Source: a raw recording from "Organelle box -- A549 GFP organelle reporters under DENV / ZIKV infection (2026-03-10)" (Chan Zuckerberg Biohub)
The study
Live A549 human lung adenocarcinoma cells, each well carrying one GFP-tagged organelle marker (NPM1, H2BC21, ACTB, SLC3A2 or G3BP1), were imaged in 3D every 6 h on a spinning-disk confocal in two uninfected wells, a Dengue-virus well and a Zika-virus well.

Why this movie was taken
It is one of 15 ACTB fields from Zika well D3, part of a collection for comparing organelle reporters with and without virus; it was not chosen for what it shows. Left: GFP-tagged ACTB (actin cytoskeleton marker), a maximum projection that may not span the cells' whole depth, shown with gamma 0.7 and fixed contrast; the brightest parts can saturate. Right: one plane of label-free phase reconstructed from brightfield, same field. 0.353 µm per pixel. Only 4 frames, at 0, 6, 12 and 18 h after the first; filming began a few hours after virus was added (exact time and dose not given). Cells can move, divide or detach unseen between frames. No channel reports which cells are infected. No bleaching, drift or focus correction was added. Fields of one well may overlap and are not independent replicates.

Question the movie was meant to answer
Do the actin reporter's level and distribution, and cell shape, number and appearance in phase, change over 18 h in the Zika-virus well, and does any change differ from uninfected wells?

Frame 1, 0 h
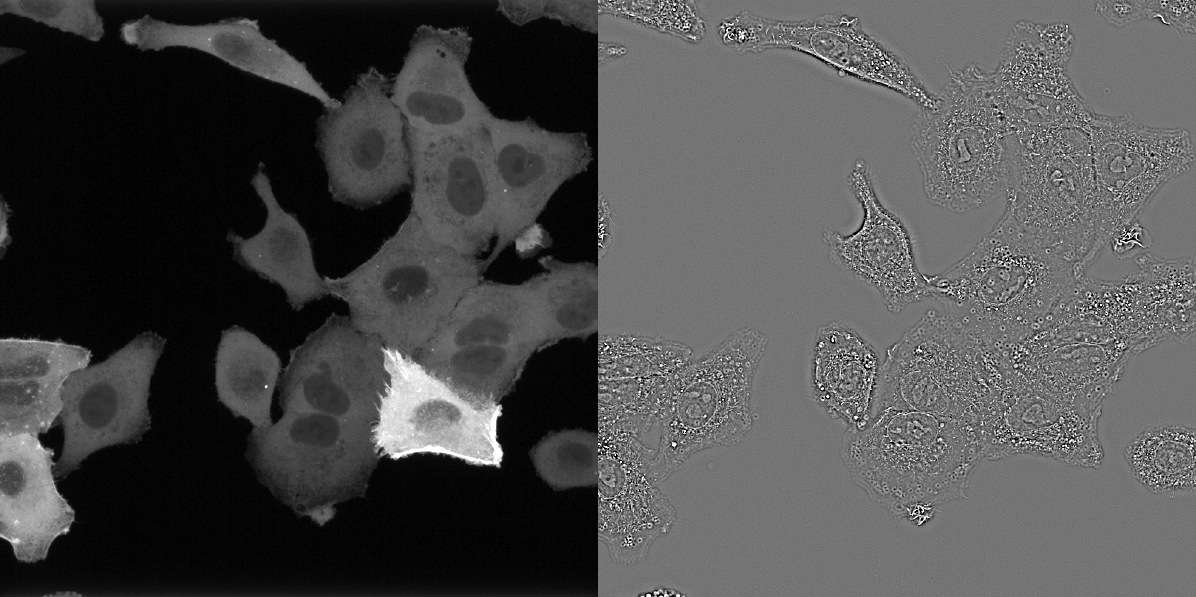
These A549 cells are lung-derived epithelial cells that spread, crawl and adhere to one another by continually remodelling actin. Monomers assemble at the cell edge into protrusive networks, while myosin pulls on bundles that carry tension between adhesions. GFP-ACTB marks both monomer and filament, so the even cytoplasmic haze is probably mostly unassembled actin plus meshwork too fine to resolve. Nuclei are darker, consistent with the known export of actin from the nucleus.

Zika virus replicates on remodelled ER membranes, and in other work it rearranges the cytoskeleton and can eventually vacuolate and kill cells. The experiment asks whether actin and cell shape register this.

At this point, a few hours after virus was added, the cells look well attached. Most form a loose, spread island with thin margins, and a few are elongated, one touching the island by a narrow tail. One cell is far brighter, with spiky edge bundles and a thick concave cable along its free side, suggesting contractile tension. It looks ordinary in phase, so its brightness probably reflects higher reporter expression. Two closely paired sets of nuclei suggest binucleate cells, though overlapping neighbours are possible. Nothing here identifies infected cells, and widespread rounding or vacuolation is absent.

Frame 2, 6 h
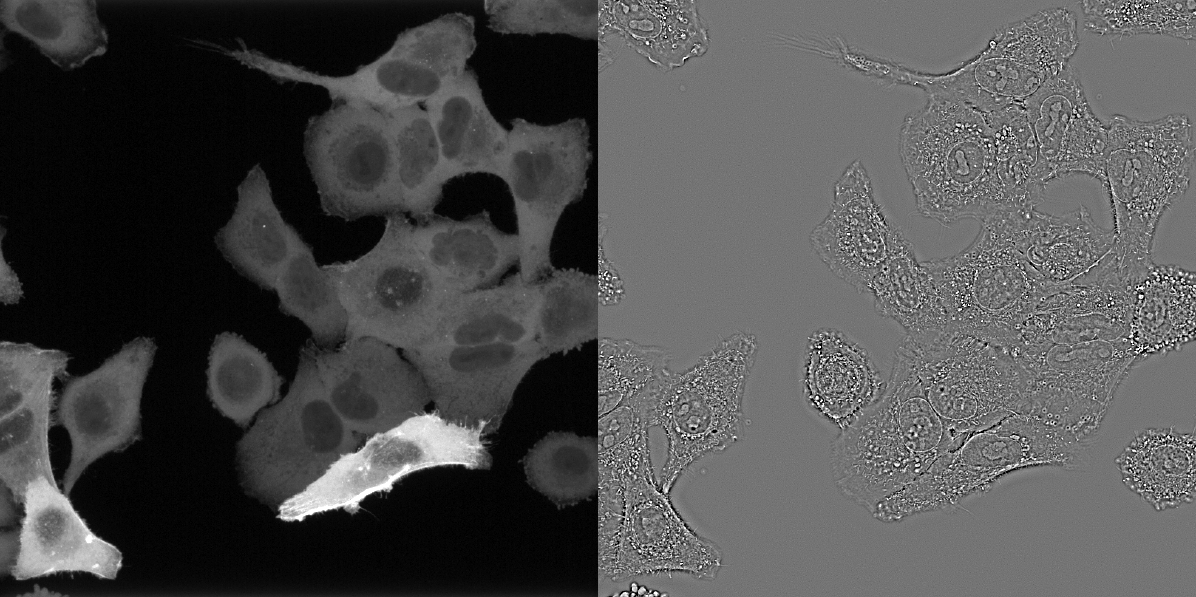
The cells are still crawling and rearranging, so their actin machinery remains able to protrude, pull and release adhesions. The elongated cell above the island has probably moved into it: a cell now at that edge trails a long tail that frays into thin retraction fibres, pointing back to where the elongated cell lay. Below it the island has pulled apart, leaving a gap about 30 µm long where cells were continuous. The very bright cell has stretched from a polygon into a spindle along its neighbours, keeping the cable on its free side and gathering parallel bundles at one tip, consistent with tension carried between end adhesions.

Where one small elongated cell stood beside the island there are now two abutting cells, probably daughters of an unseen division, though one could have migrated in. Another island cell shows what looks like a strongly lobed nucleus. In phase, though, a small curved nucleus lies beside granular cytoplasm, and both are poor in reporter, so the lobed patch is probably nucleus plus a cluster of organelles. That alone does not indicate infection. One close nuclear pair has stayed together, compatible with binucleation. The haze changes in both directions between cells and is not brighter overall. Widespread rounding or vacuolation is still absent.

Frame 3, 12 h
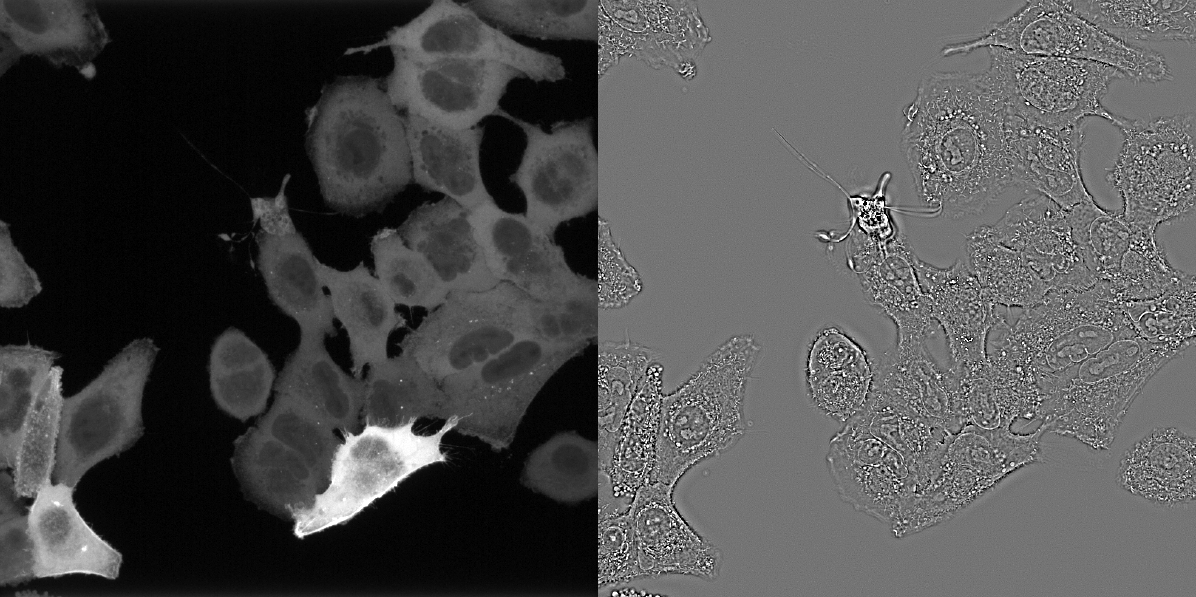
Most cells are still crawling and spreading, but one small cell or cell fragment has collapsed. It is highly refractile in phase, its actin signal is mottled by dark holes, and thin, partly beaded threads extend from it. This looks like death with contraction onto retraction fibres. It lies where the upper of the two abutting cells was, but that cell may instead be the living neighbour just below it. Zika could kill a cell this way, but so could ordinary culture death.

Several cells now hold a granular, reporter-poor patch pressed against a curved or flattened nucleus, clearest in the two cells at the top and in the dim cell at the lower left. Organelles that crowd beside the nucleus would displace actin this way. In other work Zika gathers ER into a replication compartment beside the nucleus [PMC13517270, PMC7708840], but nothing here identifies these patches. The isolated oval cell shows two reporter-poor areas split by a faint actin-rich line. They could be two nuclei, from division or binucleation, or a nucleus and such a patch, since phase gives no clear nuclear outlines. More gaps, bridged by fine strands, have opened between island cells, suggesting that junctions are being pulled apart and remade. The very bright cell has broadened, keeping its free-side cable while spikes span the gaps to neighbours. The long tail at the top has mostly withdrawn. The paired nuclei remain together, now with more actin puncta nearby, of uncertain meaning.

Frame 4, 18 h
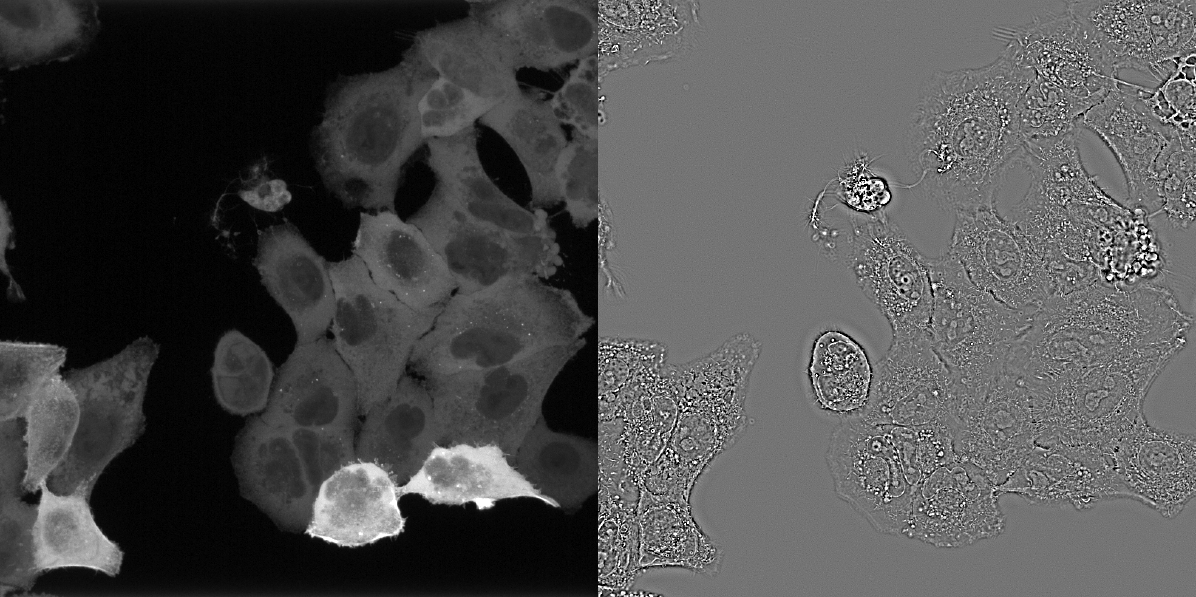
The very bright cell has most likely divided: two similarly bright cells now lie where it was, joined by a narrow bridge. Their matching brightness supports high expression inherited by both daughters. Each has re-spread with edge spikes, and the parent's long cable is gone, as expected if mitotic rounding dismantled it.

Damage has advanced alongside this growth. The collapsed cell has shrunk into a blebbed remnant with beaded threads, while its neighbour below survives. A second, blebbing cell or remnant at the island's right side is strongly refractile in phase. A very similar blebbing cell kept that form for 18 h in an uninfected well, so blebbing alone shows neither infection nor completed death. A foamy cell at the upper right has actin confined between dark vacuoles up to about 5 µm across. In other work Zika swells the ER into such vacuoles before paraptosis-like death [PMC6971992], but infection is unproven here.

In the middle of the island cells have closed their gaps to slits, while two holes over 20 µm long remain nearer the top. The paired nuclei have moved apart with an actin-rich boundary between them, so they probably belong to two cells. Several reporter-poor areas are lobed. In the dim cell at the lower left, phase shows a J-shaped nucleus curved around a granular body, so a perinuclear mass seems to be shaping that nucleus. The isolated oval cell is now partitioned by branching actin-rich lines into more than two areas.

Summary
A549 cells spread, crawl and hold their neighbours by assembling actin at their edges and pulling on it with myosin. GFP-ACTB shows the result as a cytoplasmic haze with spikes and bundles at edges. At 0 h most cells formed a loose, well-attached island. By 6 h an elongated cell had probably joined it, trailing retraction fibres, a large gap had opened inside the island, and the brightest cell had stretched into a spindle with a contractile-looking cable on its free side. Two abutting cells stood where one had been, suggesting division. By 12 h more gaps had opened, one small cell or fragment had collapsed onto beaded threads, and several cells held a granular, reporter-poor patch beside a curved nucleus. By 18 h central gaps had narrowed to slits while larger ones persisted, and two bright, bridge-linked cells lay where the brightest cell had been, most likely daughters. The collapsed cell was a blebbed remnant, a second blebbing body had appeared, and a foamy, vacuolated cell lay at the upper right. Thus local damage accompanied continued growth and movement.

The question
Partly answered, by comparing this field with a second Zika field and four uninfected fields from two wells. Actin level: median reporter signal within cells fell by about 18% here and in the other Zika field, and by about 4 to 18% in the uninfected fields, so the fall is not specific. Growth: cell-covered area rose from 42% to 52% of the field here, a relative gain of about 24%, against 40 to 66% in the uninfected fields. That hints at slower expansion, but starting density and cells crossing the edges also matter. Actin distribution changed mainly with movement, probable division, death and exclusion from perinuclear patches. Phase differed most: the share of cell area with strong granular or refractile texture rose in both Zika fields (16 to 24% here, 14 to 30% in the other) and fell in all four uninfected ones (17–26% down to 6–12%). The rise here remained, at 14 to 19%, when the most conspicuous objects were left out. Uneven focus could contribute, infection is unmarked, and one Zika well cannot separate virus from well effects.

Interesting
First, the foamy cell at 18 h confines actin between large vacuoles. This resembles Zika-induced, ER-derived vacuolation [PMC6971992], and no such foamy cell was seen in the four uninfected fields. Stress could also cause it, and the cell may have moved in from outside the field. Confidence is low to moderate; envelope-protein or double-stranded RNA staining with an ER marker, compared with mock wells, would test it. The blebbing body is weaker evidence, because an uninfected well held one like it throughout.

Second, many apparently lobed nuclei from 6 h onward are probably a curved nucleus plus a granular, reporter-poor patch beside it. Zika gathers ER into a replication compartment next to the nucleus [PMC13517270] that can be crescent-shaped [PMC7708840], and such a mass could indent the nucleus and exclude actin. Scored without knowing the well, 11 of 23 such areas looked lobed or compound at 18 h in the two Zika fields and 5 of 22 in the uninfected ones, a difference that chance could explain. The patches are clear, their cause is not; ER, DNA and double-stranded RNA labels in infected and mock wells would test it.

Third, the isolated oval cell shows two reporter-poor areas at 12 h and branching actin-rich partitions at 18 h, within one compact outline that turns more refractile. It may be two daughters that failed to separate or spread, or one cell filling with perinuclear bodies. Confidence is low for either; membrane, DNA and midbody markers imaged every few minutes would distinguish them.

